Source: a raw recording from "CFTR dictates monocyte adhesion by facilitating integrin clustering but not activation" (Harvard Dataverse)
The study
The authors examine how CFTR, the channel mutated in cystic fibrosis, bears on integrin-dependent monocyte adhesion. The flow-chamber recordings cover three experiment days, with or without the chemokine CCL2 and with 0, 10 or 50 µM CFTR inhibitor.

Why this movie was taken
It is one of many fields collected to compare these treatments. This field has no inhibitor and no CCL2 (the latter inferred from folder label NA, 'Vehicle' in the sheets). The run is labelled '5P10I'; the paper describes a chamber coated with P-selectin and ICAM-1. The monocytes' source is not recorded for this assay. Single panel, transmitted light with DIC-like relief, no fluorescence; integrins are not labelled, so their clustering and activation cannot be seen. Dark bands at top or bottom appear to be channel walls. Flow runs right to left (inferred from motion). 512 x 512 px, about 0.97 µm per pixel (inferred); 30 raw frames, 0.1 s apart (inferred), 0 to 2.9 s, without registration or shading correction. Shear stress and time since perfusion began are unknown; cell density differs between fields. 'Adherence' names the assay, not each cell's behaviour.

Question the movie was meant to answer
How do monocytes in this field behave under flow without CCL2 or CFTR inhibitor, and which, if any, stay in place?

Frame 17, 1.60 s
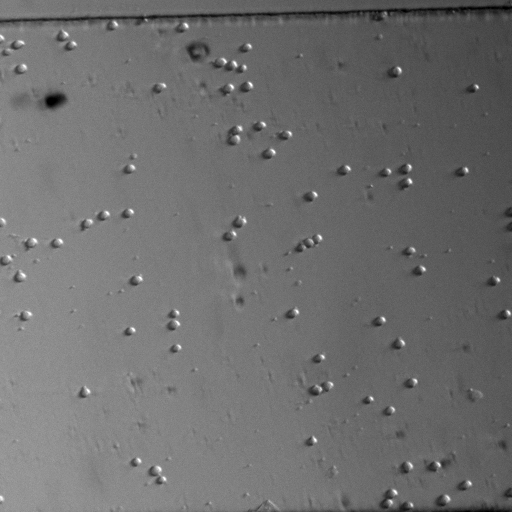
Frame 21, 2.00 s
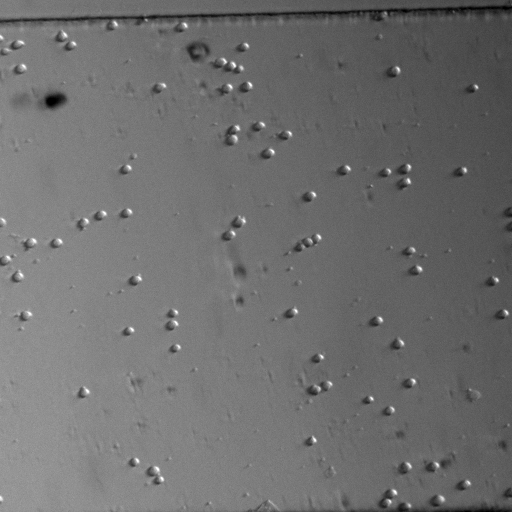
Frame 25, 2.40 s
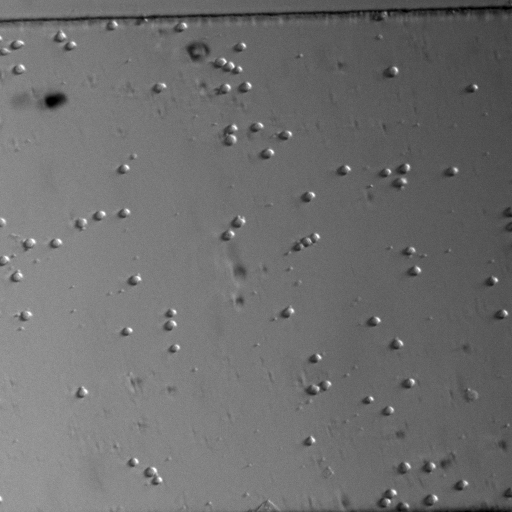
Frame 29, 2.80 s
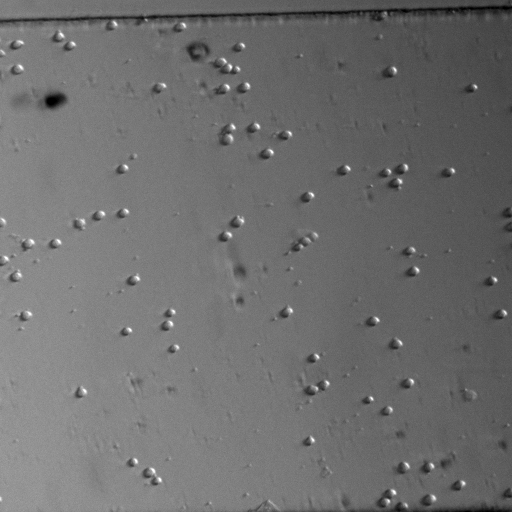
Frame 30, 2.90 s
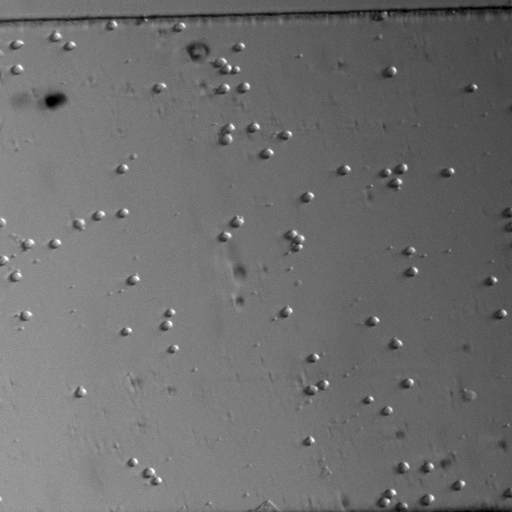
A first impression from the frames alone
Rear monocyte leapfrogs its neighbours and ends touching them on the downstream side, possibly swinging on a cell-cell bond. Frames: the rear cell is sharp at 2.7 s and pale at 2.8 s with a haze on the downstream, upper flank of the chain. At 2.9 s three sharp cells remain, one now about 20 µm further downstream, the middle cell has slipped about 6-7 µm and the leader is nearly still. The presumed hopper sits about one cell diameter from the middle cell both before and after, on opposite sides. Cells lost earlier travelled 60-170 µm in the same time, so this one was braked. Inference: it may have pivoted around the middle cell on a leukocyte-leukocyte bond, pulling that cell forward, instead of being freely released and recaught by the floor. Established elsewhere: L-selectin-PSGL-1 contacts between leukocytes support secondary capture. A swing of this kind would let a held cell rescue a released one. Identities cannot be followed through the jump.

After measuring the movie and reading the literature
Slipping monocyte rounds its neighbour and stops downstream
In one recorded event, a white blood cell losing its grip under flow went round the side of the cell in front and was sharp again just downstream of it in the last frame; two similar moves were found in other films, but whether the cells stick to each other was not tested.

What is missing comes first: no receptor was blocked, the recording ends on the frame where the cell stops, and the small contact-excess test did not favour a bond. The mechanism is therefore open.

The event itself is real. Three monocytes crept along the floor in a chain, the rear one closing on the middle one. Between frames 28 and 30 the rear cell moved 21 px (about 20 um) to the downstream side of the middle cell. The middle cell slipped about 5.5 px and the leader hardly moved. The two cells were 9.2 px apart before and about 9.7 px after.

Frame 29 recorded the move inside one exposure. The rear cell keeps 0.64 of its contrast at its start, and 0.35 lies on a trail over the middle cell's upper flank; control frames give 0.01-0.04 for the same path. A path bowed by 4 px fits better than a straight line or one passing below. A flow-parallel line 2 px higher is not far behind, and the fit leaves template misfit, so a swing at constant radius is not proven. The haze is exposure averaging, and is visible in the raw frame. Averaging of the middle cell's own slip may contribute to the fitted shape. The view is a projection, so height, and whether the membranes touched, cannot be seen.

Like-for-like leapfrogs were clear in 2 of 5 other movies, one each. Two more cells, both in one untreated field, arrived from 16 and 34 px upstream and stopped on a neighbour's lee side. Three candidates were unclear.

Several measurements go against a bond. Of three tracked hops of 17 px or more outside the main movie, two ended within 13 px of a cell, where chance is about 0.25 each. A CCL2 cell that had leapfrogged then left its neighbour and stopped on the floor. Another hopped from 11 to 18 px separation. A released cell in the main movie passed a neighbour and was gone, and one lee-side cell was later lost. An isolated wall cell moved about 13 px.

So the neighbour probably shaped the path (80%), but a load-bearing cell-cell bond is about 35%, similar to steric guidance with floor recapture. Long floor tethers, published in neutrophils, are a further rival. Secondary capture of monocytes by adherent leukocytes is already known; only retention by swinging to the lee side may be new. The source paper could not be opened. Faster recording, low density and L-selectin or PSGL-1 blockade would decide.

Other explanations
1) Steric or hydrodynamic guidance plus recapture by the coated floor, about 40%. For: excluded volume alone gives a bowed path at contact distance; floor stops are seen after cells leave contact. Against: it gives no pull on the middle cell, though a push could move it. 
2) Release of one floor tether and arrest by a longer one, about 18%. For: tethers of 2-30 um and microjumps are published; about 8 non-contact cells (nearest neighbour 17-55 px before) hopped 7-10 px over two frames; a wall-side cell in NA_field_6 moved about 13 px in one frame (excluded from a check by the edge margin). Against: 0 of those 8 non-contact cells hopped more than 10 px; but the 45 px hop also began 34 px from any neighbour and ended at one. 
3) Rear and middle exchange identity, about 4%: RSS 80,226-85,788 against 69,027. 
4) New cell replacing a lost one, about 2%: the exposure budget (0.64 + 0.35) and trail argue against it. 
5) Camera or focus artefact, about 1%: leader unchanged in frame 29. AVI compression was not tested.

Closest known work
Nearest opened: PMC6527602 (passages; review). It says L-selectin/PSGL-1 contacts support secondary tethering of monocytes to already adherent leukocytes, citing Lim et al. 1998 (J Immunol 161:2501, on secondary capture in human monocyte adhesion to P-selectin; title seen in the reference list, not opened). Same: monocytes, P-selectin floor, flow, a held cell as capture site. Differs: there bystander cells tether to adherent ones; here a cell already touching its neighbour moves to its lee side, without any blockade. Left as possibly new: the within-exposure path and the idea of retention, not capture. 
PMC4928115 (passages): neutrophil tethers of 2-30 um, microjumps on tether break, sideways pivoting on off-centre tethers. Same: sudden hop and pivot. Differs: single cells and floor anchors. 
PMC3281875 (abstract): local shear around adherent cells and cell-cell interaction near the wall; relevant to the hydrodynamic rival. 
PMC5437312 (abstract): L-selectin bonds with PSGL-1 on other leukocytes.

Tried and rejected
Straight path, path below the neighbour and exchanged identities fitted worse than the 4 px bow; the same fit gave almost no path in frames 25-27. A contact-excess test was too small and did not reach significance. Many automatic losses were false (wall, debris, merged cells), and the three-frame search misses crowded events. An earlier draft said isolated cells make only short hops and that the cell 'stays held'; both were too strong. Could not be run: ligand blockade, faster frames, density series, frames after 30.

